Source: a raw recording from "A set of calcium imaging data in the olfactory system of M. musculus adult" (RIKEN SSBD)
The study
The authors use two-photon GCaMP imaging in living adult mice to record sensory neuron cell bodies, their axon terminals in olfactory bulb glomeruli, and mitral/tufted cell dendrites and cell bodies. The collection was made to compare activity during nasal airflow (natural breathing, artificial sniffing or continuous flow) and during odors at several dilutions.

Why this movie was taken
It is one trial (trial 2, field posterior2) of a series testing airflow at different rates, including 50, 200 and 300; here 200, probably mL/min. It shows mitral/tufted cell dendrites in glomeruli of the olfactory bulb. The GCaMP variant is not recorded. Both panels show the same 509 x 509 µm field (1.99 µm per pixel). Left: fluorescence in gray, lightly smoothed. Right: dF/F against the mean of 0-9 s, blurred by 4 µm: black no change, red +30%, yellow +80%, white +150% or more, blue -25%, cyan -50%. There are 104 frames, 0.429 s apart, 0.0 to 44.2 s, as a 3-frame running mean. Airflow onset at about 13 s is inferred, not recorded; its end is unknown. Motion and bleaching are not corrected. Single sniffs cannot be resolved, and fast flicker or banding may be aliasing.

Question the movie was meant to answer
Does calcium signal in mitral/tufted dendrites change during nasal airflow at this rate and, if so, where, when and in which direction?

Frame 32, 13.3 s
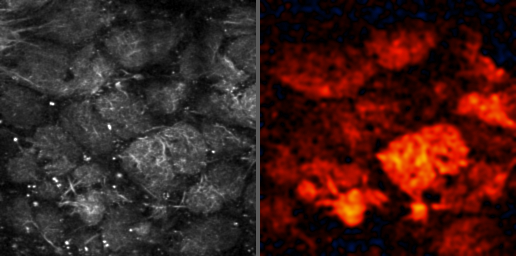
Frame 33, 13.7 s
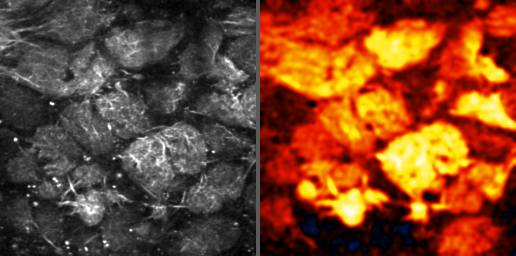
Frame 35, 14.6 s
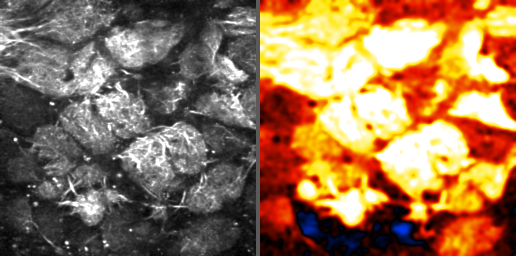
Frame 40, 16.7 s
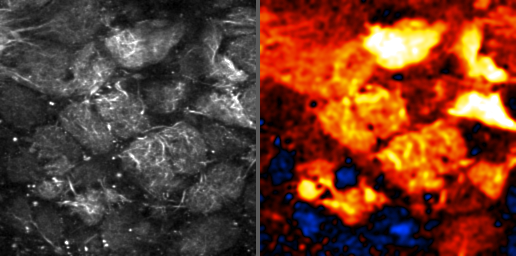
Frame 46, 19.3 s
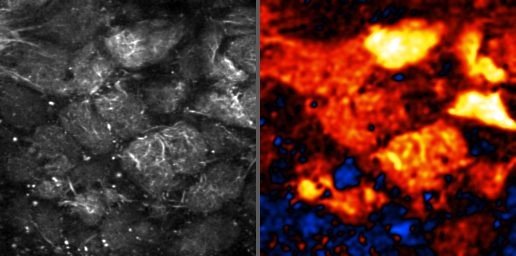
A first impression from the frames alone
One tuft switches from excitation to lasting suppression during the same stimulus. Frames: the tuft joins the onset rise (about +60% at 14.6 s), crosses baseline near 16 s, and stays about 7-14% low until after 24 s while touching neighbours remain raised. Indicator decay alone should not undershoot. Inference: delayed periglomerular or granule inhibition, or paused spontaneous input, outlasts its brief excitation. The notes say the suppression outlasted the neighbours' activity in a trial at rate 50, which weakens simple dependence on those neighbours.

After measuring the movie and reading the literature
One glomerulus flips from excitation to lasting suppression
When air flows through the mouse's nose, one small cluster of output-neuron dendrites in the olfactory bulb brightens for about two seconds and then dims below its resting level, clearly in five of six trials and weakly in the sixth, at the highest flow.

Three tests could not be run: there is no focus stack, no movie without airflow and no glutamate or drug experiment. Cause is therefore untested, and everything comes from one field.

Airflow into the nose excites most mitral/tufted dendrites in this field. One small, well-outlined glomerulus, about 36 x 44 µm, joins the burst and then changes sign. In the main movie it peaks at +65% on the dF/F panel, crosses rest at 16.3 s and averages -14% from 19 to 23 s, while the central, lower-left and left glomeruli stay raised. Rest windows of equal length never fall below -2.8%.

The undershoot is clear in five of six trials, where every late frame lies below the resting minimum. At rate 300 only 2 of 10 frames do, and the value depends on where the region is placed. Light from bright neighbours may hide it there; subtracting estimated glow equalises the trials, but the coefficient is my choice. Frame averaging and blurring smear the onset and mix in neighbour light, but cannot create a seven-second dip; it survives taking every third frame in the five clear trials.

The tuft is not unique. A left-edge patch behaves likewise in all four rate-200 trials, and at rate 50 the undershoot is widespread, with another glomerulus as deep (-21%).

Rate 50, a single trial, is the informative comparison. The three touching glomeruli have dropped to -3 to -11%, yet the tuft is as suppressed as at 200. Their sustained activity is not required. However, two other nearby structures were active, so lateral inhibition is not excluded. The same trial argues against focus change: tissue around the tuft keeps its brightness and fine texture while the tuft loses a fifth of its light. The puncta control failed.

At 50 the tuft rebounds near 24 s; at 200 and 300 it recovers at 27-29 s. Other glomeruli do not show this rate dependence, so I make no general claim.

An undershoot needs resting activity to lose. The tuft is among the more variable places at rest, which fits but does not prove this. The first reader's preferred cause, delayed inhibition, is possible. Elsewhere suppressed mitral/tufted calcium usually came with reduced glutamate, whereas input-output imaging found polarity switches only in the output.

The nearest paper opened, PMC8474650, already reports polarity-switching output glomeruli with odor pulses. What remains is a repeated switch within one airflow step without added odor. The likely source paper could not be opened and may show it. I class this as a new case of a known kind.

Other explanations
1. Axial movement or swelling, about 7%. For: field high-pass correlation drops to 0.76 in the main movie, and tuft texture gain falls to 0.52 at rate 50. Against: at rate 50 the surrounding 15-45 px keep their texture (correlation 0.89, gain 0.91, mean 0.98) while the tuft mean falls to 0.80, and texture returns (0.90, gain 1.00). Indirect, since no z-stack exists.
2. Blood absorption or a global dip, about 5% as full cause: at rate 50 the tile median is -3.8%, the tuft -19.5%.
3. Neighbour glow: adds light, so it hides the dip. It does explain most of the extra dip at about 24 s at rates 200 and 300.
4. Indicator decay: cannot cross a steady baseline (established knowledge).
5. Chance high baseline: unlikely in six trials.
6. Lateral inhibition: the three touching glomeruli need not stay active (rate 50, one trial), but two other nearby active structures, distant glomeruli, granule cells and feedback all remain possible.

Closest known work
Nearest: PMC8474650 (passages opened): mitral/tufted glomeruli that switch polarity (increase to the first odor pulse, suppression to later ones, 18/500), with 9/500 suppressed; inputs showed no such switch. Same: polarity switch in output glomeruli. Left as new: one repeated switch within a single airflow step without added odor.
PMC8059884 (passages opened): biphasic glutamate input in 3.5% of glomerulus-odor pairs; suppressed mitral/tufted calcium nearly always came with reduced glutamate. Differs: odor.
PMC6597857 (passages opened): clean-air inhalation suppresses some cells (21/231 superficial tufted, 2/89 mitral), visible only with ongoing activity. Differs: cell bodies, single inhalations.
PMC13116878 (opened): stable glomerulus-specific resting activity, partly airflow-driven. Differs: no airflow-step time course.
PMC3027679 (passages opened): flow rate reshapes respiration-locked excitation and suppression in rat units. Differs: spikes.
PMC8578712, PMC11908152: abstracts only. PMC6474342 unavailable.

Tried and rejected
- Puncta as z-motion control: 41 puncta, medians -21 to +54% because dendrites lie beside them; no conclusion.
- Depth against neighbour activity by trial (n=6): raw depth is shallowest where the surround is brightest; after glow subtraction this no longer holds, so no biological correlation is claimed.
- 'Neighbours silent at rate 50': rejected; two nearby structures were active at +57% and +76%.
- Flow rate setting the ending as a general rule: not kept. The glomerulus at x 203, y 205 is low after flow at all three rates, and the oval one is raised after flow at all three.
- Separate off-response at 24 s: mostly loss of neighbour light.
- Tuft as the only, or deepest, site: rejected.
- Duplicate trials: rejected; correlations with the main movie in the first three comparisons are 0.87-0.96, and 0.82 at rate 50, not 1.

